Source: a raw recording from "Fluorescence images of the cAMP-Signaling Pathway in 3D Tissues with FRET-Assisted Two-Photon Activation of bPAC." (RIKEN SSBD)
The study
2pabPAC joins the light-activated adenylyl cyclase bPAC to mTFP1, meant to absorb two-photon light and pass the energy to bPAC by FRET, so that cAMP production can be aimed at chosen cells. PKA activity is read with the FRET sensor Booster-PKA in MDCK cysts and in the liver of sensor-transgenic mice.

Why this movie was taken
One of several control recordings with the Y72L mutant, inferred to disable mTFP1; others use 2pabPAC or lack it. Mouse hepatocytes (in vivo, inferred), two-photon imaging at 1040 nm. Left: sensor brightness. Right: smoothed acceptor/donor ratio over the baseline median, blue 0.85 to red 1.45 or more, shaded by brightness; higher means more PKA activity. Frames 1-5: baseline, 0-121 s. Frames 7-11: after local two-photon stimulation of 2 cells (per file name), 200-321 s. Frames 13-17: after whole-field one-photon light (mercury lamp, inferred), 374-495 s. Interval 30 s within runs; black frames 6 and 12 mark the pauses, when light is inferred to have been given. Target positions, doses and exact times are unknown. Mean of 5 central planes 2 µm apart; 0.530 µm/pixel; no motion or bleaching correction, so bleaching can shift the ratio slowly.

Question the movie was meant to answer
With the Y72L mutant, does the PKA sensor ratio change after local two-photon or whole-field light, and if so, where?

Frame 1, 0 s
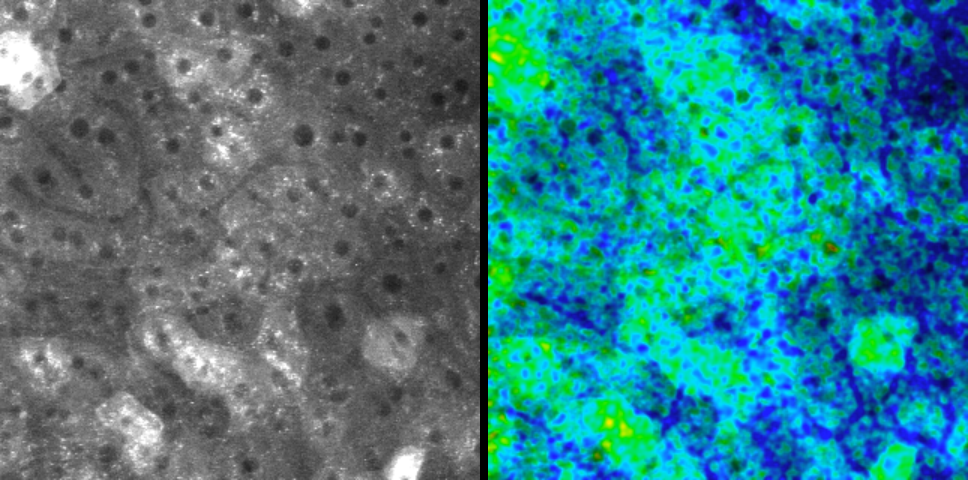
These are hepatocytes packed into plates in what is probably a living mouse liver, each loaded with the PKA sensor Booster-PKA. The sensor fills the cytoplasm and is largely kept out of the round nuclei, which stand out as dark discs, some paired as expected for binucleate hepatocytes. Darker seams between cells are probably sinusoids.

In liver, glucagon or adrenaline normally drives adenylyl cyclase. The resulting cAMP frees PKA's catalytic subunits, which promote glycogen breakdown and gluconeogenesis. PKA also phosphorylates the sensor's substrate segment, folding it so that FRET rises; phosphatases reverse this. Here bPAC should supply the cAMP when lit. If the Y72L change disables mTFP1, two-photon light should feed bPAC poorly, whereas direct one-photon light could still activate it.

The tissue sits near a ratio of 1, but only because the ratio is scaled to its own baseline, so absolute PKA activity is unknown. In neurons, wild-type bPAC raises resting PKA activity even in the dark (PMC8522238). The ratio is patchy: a few strongly fluorescent hepatocytes and a central band read higher than the dimmer cells toward one side. Since the higher ratios often coincide with brighter cells, expression level or background may contribute, so this is not yet evidence of differing PKA activity. The fine mottling is probably mostly photon noise, and the bright cytoplasmic specks may be autofluorescent lysosomes or lipofuscin. Which cells carry the actuator cannot be told from this frame.

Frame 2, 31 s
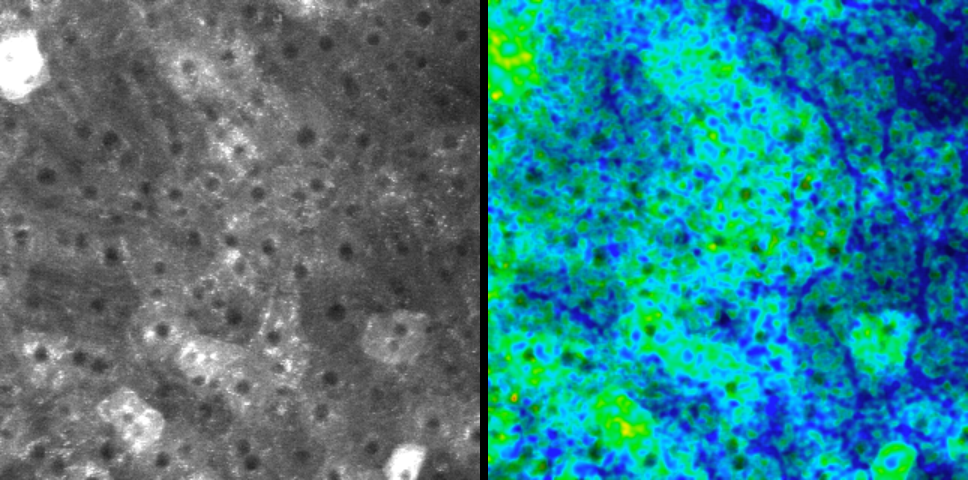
PKA activity appears to stay at its pre-stimulus level over these 30 s. The same strongly fluorescent hepatocytes and the central band still read higher, the dimmer cells toward one side still read lower, and no cell or patch shows a sustained rise or fall. The fine mottling has rearranged at random within the cells, which supports reading it as noise rather than local kinase activity.

What did change is the layer of tissue in view. Several nuclei have vanished or shrunk while others have appeared, and the brightest hepatocyte at the edge is cut to a narrower profile. The liver has therefore probably moved in depth, as expected if breathing or gut movement displaces it in a living animal. The sharper, branching low-ratio seams among the dimmer cells may be sinusoids or cell borders entering this layer. Their fluorescence is scarcely below that of the cells beside them, so lack of sensor does not by itself explain the low ratio; their identity is open, and they need not mean a drop in PKA activity. Later responses will have to exceed this motion-driven variation.

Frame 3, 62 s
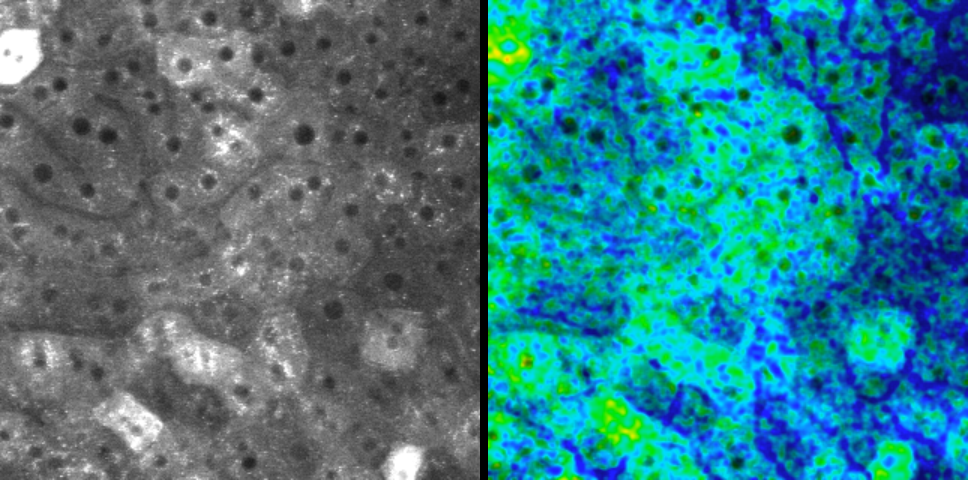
PKA activity still looks basal. The strongly fluorescent hepatocytes and the central band keep their higher ratios, the dim cells toward one side stay low, and the mottling has reshuffled without leaving any cell clearly higher or lower.

The tissue in view has shifted again. Large, crisp nuclei now fill a region where few were distinct 30 s ago, and the brightest hepatocyte at the edge shows two nuclei, marking it as binucleate. The range of nuclear sizes probably reflects hepatocyte polyploidy as well as where each nucleus is cut. Curved dark channels, probably sinusoids, have emerged between the dim cells. New low-ratio seams also run between cells near the lower edge, so local ratio dips can arise from anatomy passing through the layer, without any loss of kinase activity. The liver has probably moved in depth, though steadier tissue during the five-plane stack could also sharpen the nuclei.

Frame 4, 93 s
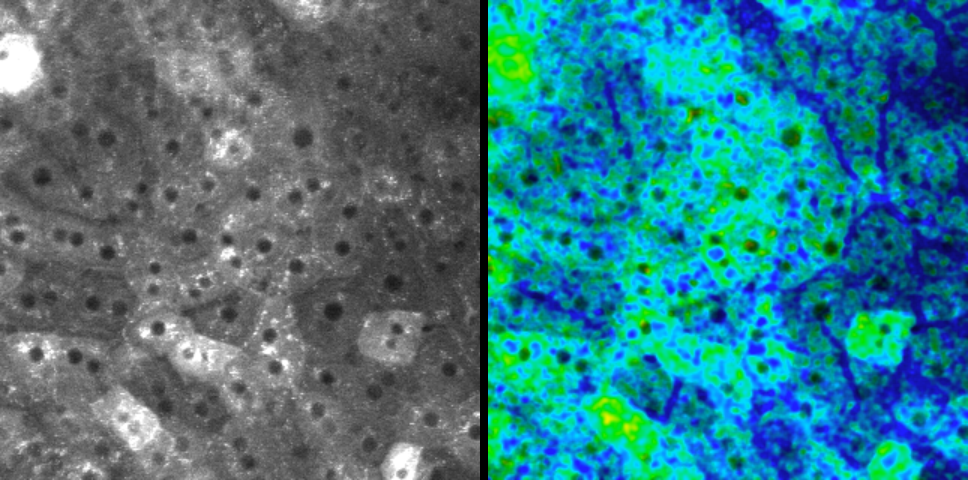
PKA activity still appears basal, with no stimulus yet given. The central band and strongly fluorescent hepatocytes keep their higher ratios and the dim cells their lower ones. The square, strongly fluorescent hepatocyte among the dim cells reads slightly higher than at 62 s. However, its two nuclei are now clearer, so a different slice through it could explain this, and the change is within the baseline scatter.

The layer in view has shifted again. Nuclei have faded in the upper part of the field, while crisp ones have appeared across the middle and lower parts, some paired. This uneven replacement suggests that the liver tilted or deformed as well as moved in depth. Low-ratio seams now outline several dim hepatocytes more completely, as expected of a sinusoidal network. The curved dark channels noted at 62 s have faded and did not match the lowest-ratio seams, so some may instead have been shadows of overlying vessels.

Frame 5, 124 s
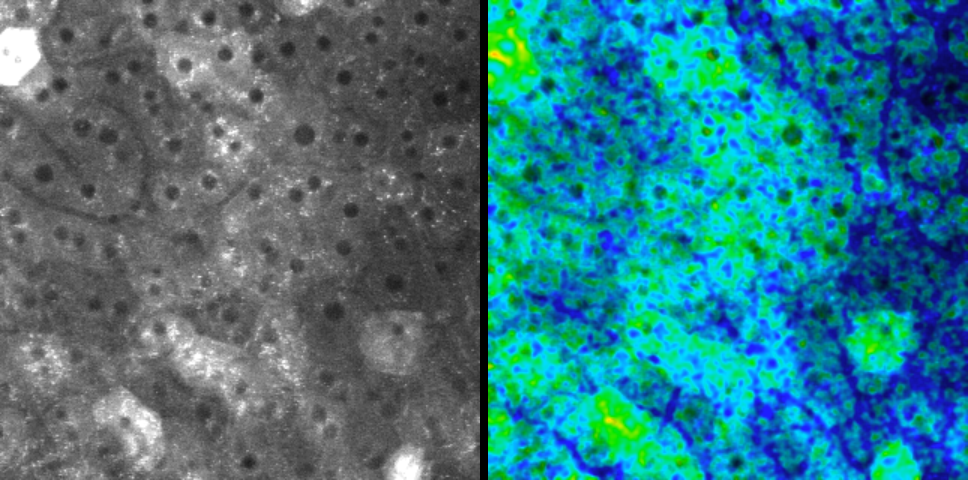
PKA activity remains basal in this last frame before the first light pause. The central band and strongly fluorescent hepatocytes still read high and the dim cells low, with no coordinated rise. The brightest hepatocyte at the edge now has streaks of higher ratio, but they fill only part of the cell and appear as its outline and nuclei change. A different slice, or signals near the detector's limit, is more likely than a real PKA rise, which would probably spread through the cytoplasm.

The liver has probably tilted or deformed again: nuclei are crisp across the upper field and have blurred or vanished in the lower left and centre. The curved dark channels are back, so the tissue seems to move back and forth rather than drift one way. They dim the sensor without a matching low-ratio line, which favours shadows of overlying vessels. The baseline thus sets a stable regional pattern, but single-cell changes this small cannot count as responses.

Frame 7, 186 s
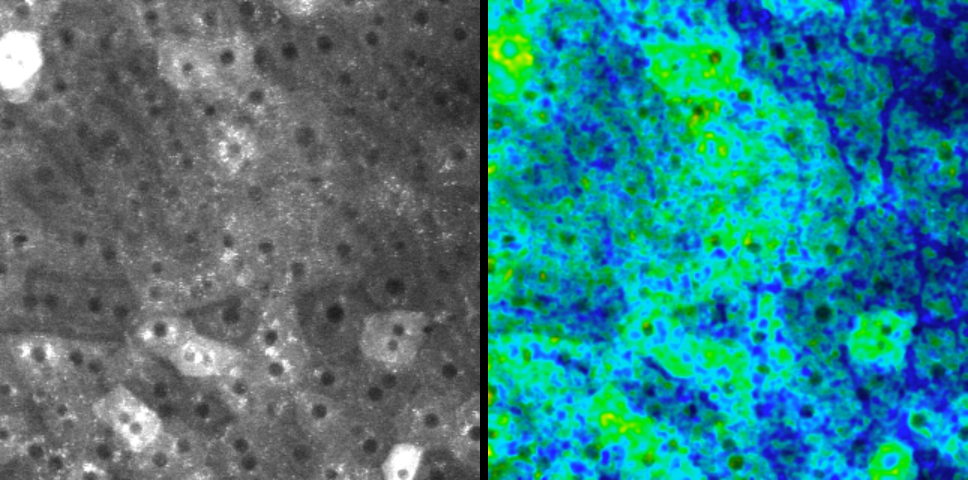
PKA activity has probably risen weakly in one cluster of hepatocytes at the upper end of the central band, the first local change after the two-photon light. The two adjoining strongly fluorescent cells there gained across their cytoplasm, and so did the cells just below. The patch covers about 2,500 square micrometres, so it holds more cells than the two reported targets. Its mean ratio rose by about 0.07, several times the regional baseline scatter, while the rest of the tissue barely moved. No comparable patch appeared at any baseline layer, so a different slice is an unlikely cause.

The rise is roughly a quarter to two-fifths as large as the local responses in recordings with intact 2pabPAC. Y72L may therefore weaken the two-photon route without closing it, or bPAC may absorb some two-photon light itself; cAMP passing through gap junctions could have widened the patch. However, the targets are unknown, and the patch lies about 80 µm from the field centre, where intact 2pabPAC responses were found. A local effect of the laser on the sensor is also possible, and whether the rise fades will help decide.

The liver has again shifted or deformed: many upper nuclei have blurred, while cell outlines and paired nuclei have sharpened lower down. The square hepatocyte stays within its baseline range.

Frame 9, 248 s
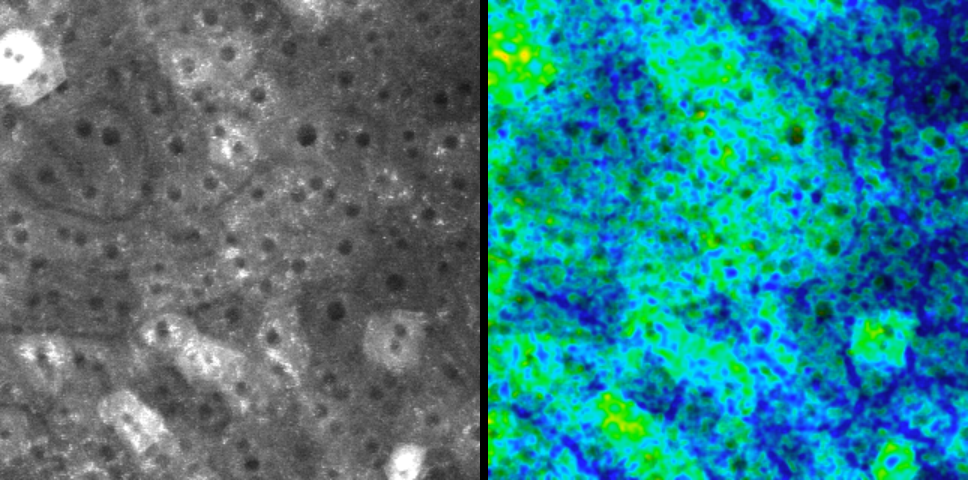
The weak PKA rise at the upper end of the central band is fading. The cluster's excess ratio has fallen from about 0.07 at 186 s to 0.02-0.03. It had already lost about two-fifths by 217 s, while nearly the same layer stayed in view, so movement into another slice does not account for the decline. The fall resembles the decay after local light in recordings with intact 2pabPAC, as expected if bPAC switches off, phosphodiesterases clear cAMP and phosphatases reset the sensor. Fading also argues against permanent donor bleaching by the laser. A response confined to these cells remains the likeliest reading, though it is small and the targets are unknown.

The brightest hepatocyte at the edge now shows two nuclei, and a fluorescent neighbour has come into view beside it. The larger high-ratio patch there therefore largely reflects more sensor-rich cytoplasm in the layer, not PKA activity spreading between cells.

Curved dark channels again loop around dim hepatocytes with crisp nuclei, much as in baseline, supporting back-and-forth movement. Low-ratio seams have broken up among the upper dim cells and sharpened lower down, probably as different structures cross the layer.

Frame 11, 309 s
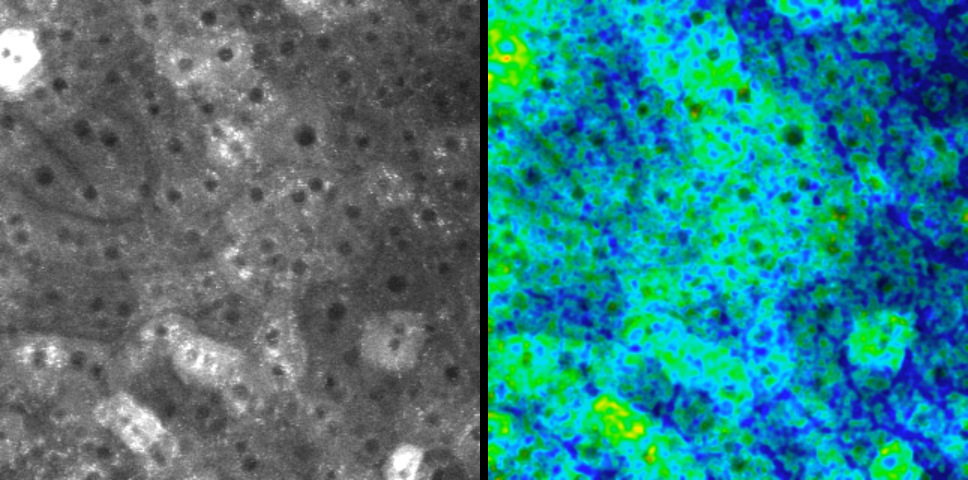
PKA activity in the upper cluster has nearly returned to its pre-stimulus level as this run ends. About two minutes after the pause, the excess is roughly 0.02, about a quarter of what it was at 186 s. The weak local rise was thus transient, with an apparent half-time of about a minute. No other group of hepatocytes has developed a sustained, cell-wide rise, so slow cAMP build-up elsewhere over this window becomes less likely. Such a small response fits Y72L impairing, perhaps incompletely, the energy transfer to bPAC, but a target that was only partly hit would look similar.

The elongated, strongly fluorescent hepatocyte in the lower left has somewhat more high-ratio patches, but they dipped and returned as its visible nuclei changed, so slicing and noise explain them adequately. A few small high-ratio spots at the edge of the central band fall on or beside dim nuclei, where few photons make the ratio unreliable; they are weak evidence for nuclear PKA.

The brightest hepatocyte's fluorescent neighbour has mostly left the layer, and the high-ratio patch has shrunk with it, supporting the earlier slice explanation. Low-ratio seams again run more continuously between the upper dim cells, so the liver is still moving.

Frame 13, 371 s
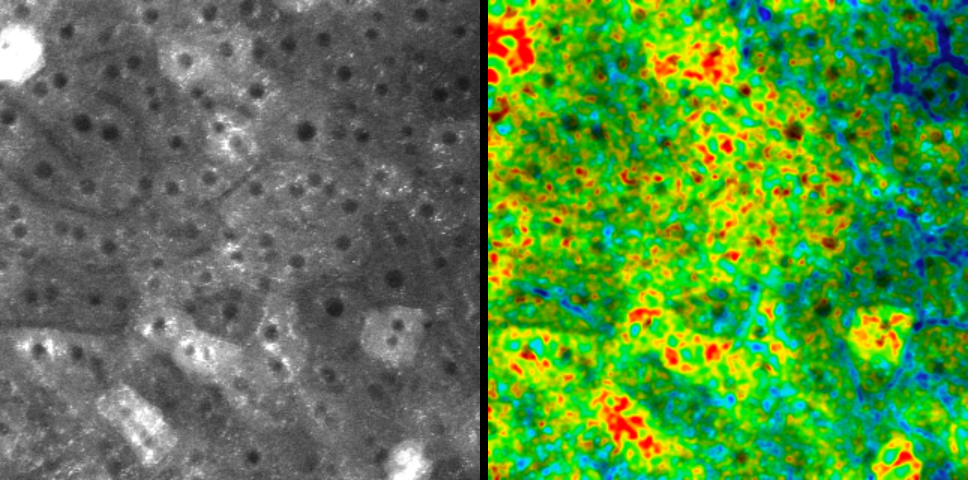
PKA activity has probably risen across nearly all the hepatocytes in view, by far the largest response in this movie. The central band moved from about 1.01 to about 1.22 on the ratio scale, and the dim cells rose by about 0.14 to 0.22. The square binucleate hepatocyte and the elongated one in the lower left are still recognisable and rose through much of their cytoplasm. Slicing alone therefore cannot explain it, although crisper nuclei show that the layer shifted again.

The likely cause is whole-field one-photon light exciting bPAC directly, bypassing disabled mTFP1, so that cAMP freed PKA. The breadth could reflect widespread actuator, or cAMP spreading through the gap junctions that join hepatocytes and can pass it (PMC3887319). The onset fell within the pause and was not seen.

The rise keeps the baseline pattern, with the narrow seams still lowest. Lamp bleaching of the sensor's donor could also raise the ratio this broadly, but in a recording lacking 2pabPAC the same kind of light raised it by only about 0.03. Most of the present rise, near 0.19 on average, therefore probably needs the actuator.

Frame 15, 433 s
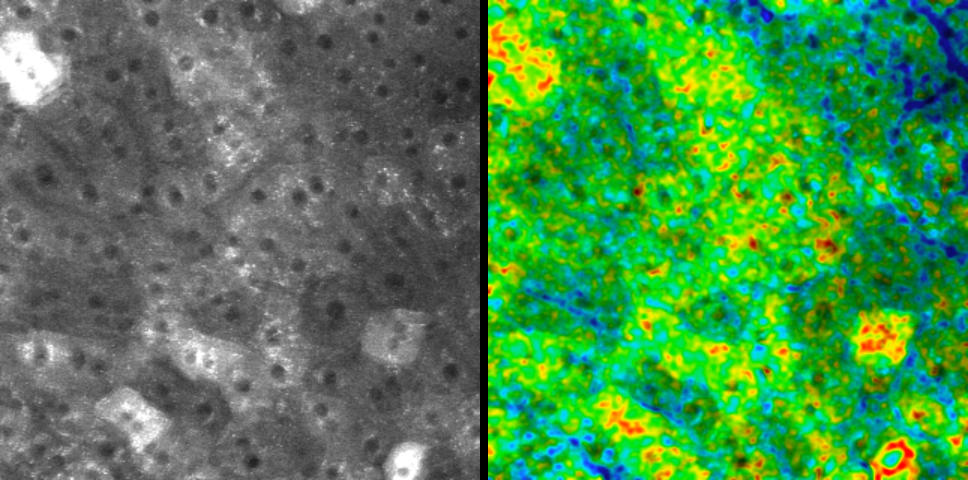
PKA activity is starting to fall back after the one-photon light, but unevenly across the liver. In the minute since 371 s, the central band went only from about 1.22 to 1.17, and hepatocytes on the far side of the band from the square cell lost about a third of their gain. Even these remain far above their pre-light level. The elongated, strongly fluorescent cell in the lower left falls while still recognisable, so slicing alone is unlikely to explain the decline.

Around the square binucleate hepatocyte, by contrast, the whole neighbourhood has not begun to fall: dim and strongly fluorescent cells alike hold their ratio or rise slightly. A lag shared by so many cells points to cAMP staying up longer there, or to slower phosphatase reset, rather than to one unusual cell or slice; the cause is not shown.

Reversal elsewhere favours signalling over permanent donor bleaching. In neurons, currents driven by bPAC's cAMP fall by half in about 10 s (PMC8522238), so the slow fall here probably reflects PKA and sensor dephosphorylation more than bPAC itself.

The strongly fluorescent cell at the lower edge has a low-ratio centre inside a high rim. The same centre was low before any light, and its fluorescence is brightest there, so it need not mean PKA is confined to the periphery.

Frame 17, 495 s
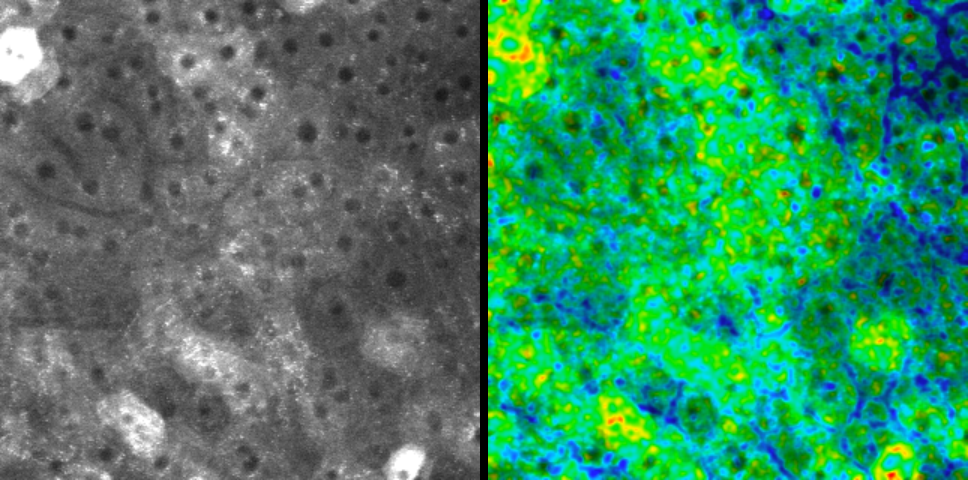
PKA activity continues to subside across the liver but is still clearly raised. The central band reads about 1.11 against 1.01 before the one-photon light, so nearly half of its gain remains, and dim hepatocytes keep a similar share. The square binucleate hepatocyte and its neighbourhood, which lagged at 433 s, have now fallen too, though they keep slightly more of their gain than the rest. Their delay was therefore temporary.

This gradual return probably reflects phosphodiesterases having cleared cAMP while phosphatases still reset the sensor. In neurons, cAMP made by a bPAC variant clears within seconds, but the PKA sensor needs about 10 min to return to baseline (PMC8522238), so two minutes would be too short for full recovery. A small part of the excess may be lamp bleaching, since the ratio rose by about 0.03 and barely recovered in a recording without 2pabPAC.

The lower-edge cell's rim has fallen while its brightest centre stays low, and the brightest hepatocyte shows a similar low centre, as both did before the light. These centres follow brightness, perhaps through detector saturation, rather than the PKA response.

Overall, Y72L liver showed a weak, transient rise in one cell cluster after local two-photon light, and a broad, partly reversed rise after whole-field light, probably from direct bPAC activation.

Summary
These hepatocytes, probably in a living liver, carry Booster-PKA, whose ratio rises when cAMP frees PKA to phosphorylate the sensor and falls as phosphatases reset it. From 0 to 124 s, PKA activity looked steady, with a stable regional pattern: a central band and strongly fluorescent cells read high, dim cells low. The tissue shifted in depth throughout, changing which nuclei were in view. After the first pause, a cluster of hepatocytes at the upper end of the band rose by about 0.07 (186 s), then faded with a half-time near one minute; the rest of the tissue barely changed.

After the whole-field light, the ratio was already raised across nearly all hepatocytes at 371 s, from about 1.01 to 1.22 in the central band. Most of the tissue then fell over two minutes, but the region around the square binucleate cell stayed up until 433 s. By 495 s nearly half of the rise still remained (about 1.11 in the band). The likeliest sequence is that light excited bPAC directly and PKA became active; bPAC then switched off, phosphodiesterases cleared cAMP and phosphatases slowly reset the sensor.

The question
The movie answers it partly. After local two-photon light, the ratio rose weakly and transiently in one patch of about 2,500 square micrometres. It exceeded anything in this movie's baseline and faded partly while the same layer was in view, so motion is an unlikely cause. It was roughly a quarter to two-fifths the size of responses in intact 2pabPAC recordings, with a similar decay. This fits Y72L weakening rather than abolishing two-photon activation. It is not proof: target positions are unknown, the patch lies about 80 µm from the field centre, where intact responses were found, and another Y72L recording showed no local rise.

After whole-field light, the ratio clearly rose across the field (frame 13), in bright and dim cells, then partly reversed (frames 14-17). Direct bPAC activation is probable: in a recording without 2pabPAC the ratio rose by only about 0.03 and barely recovered, against about 0.19 here. The lamp doses may not match exactly.

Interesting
1. The local response was wider than the two reported targets, and nearly the whole tissue answered the lamp. Actuator may be widespread, or gap junctions, which can pass cAMP (PMC3887319), may share it. The breadth is clear; the cause is uncertain. Sparse bPAC expression, with and without gap-junction block, would separate them.

2. Recovery was regionally uneven and incomplete. The neighbourhood of the square cell, not just that cell, had yet to fall at 433 s. Phosphodiesterase or phosphatase activity, or local light dose, may differ. Slow recovery itself is expected: in neurons, cAMP from a bPAC variant clears in seconds but the PKA signal takes about 10 min (PMC8522238). Longer recordings with phosphodiesterase inhibitors, a cAMP sensor and a phosphorylation-dead sensor would test this.

3. The regional ratio pattern persisted before, during and after the response. It could reflect lobular zonation of PKA activity, but it partly follows sensor brightness, so background or expression is at least as likely. The pattern is clear; zonation is a guess. Staining for glutamine synthetase and E-cadherin afterwards, plus PKA inhibition and the dead sensor, would distinguish these.

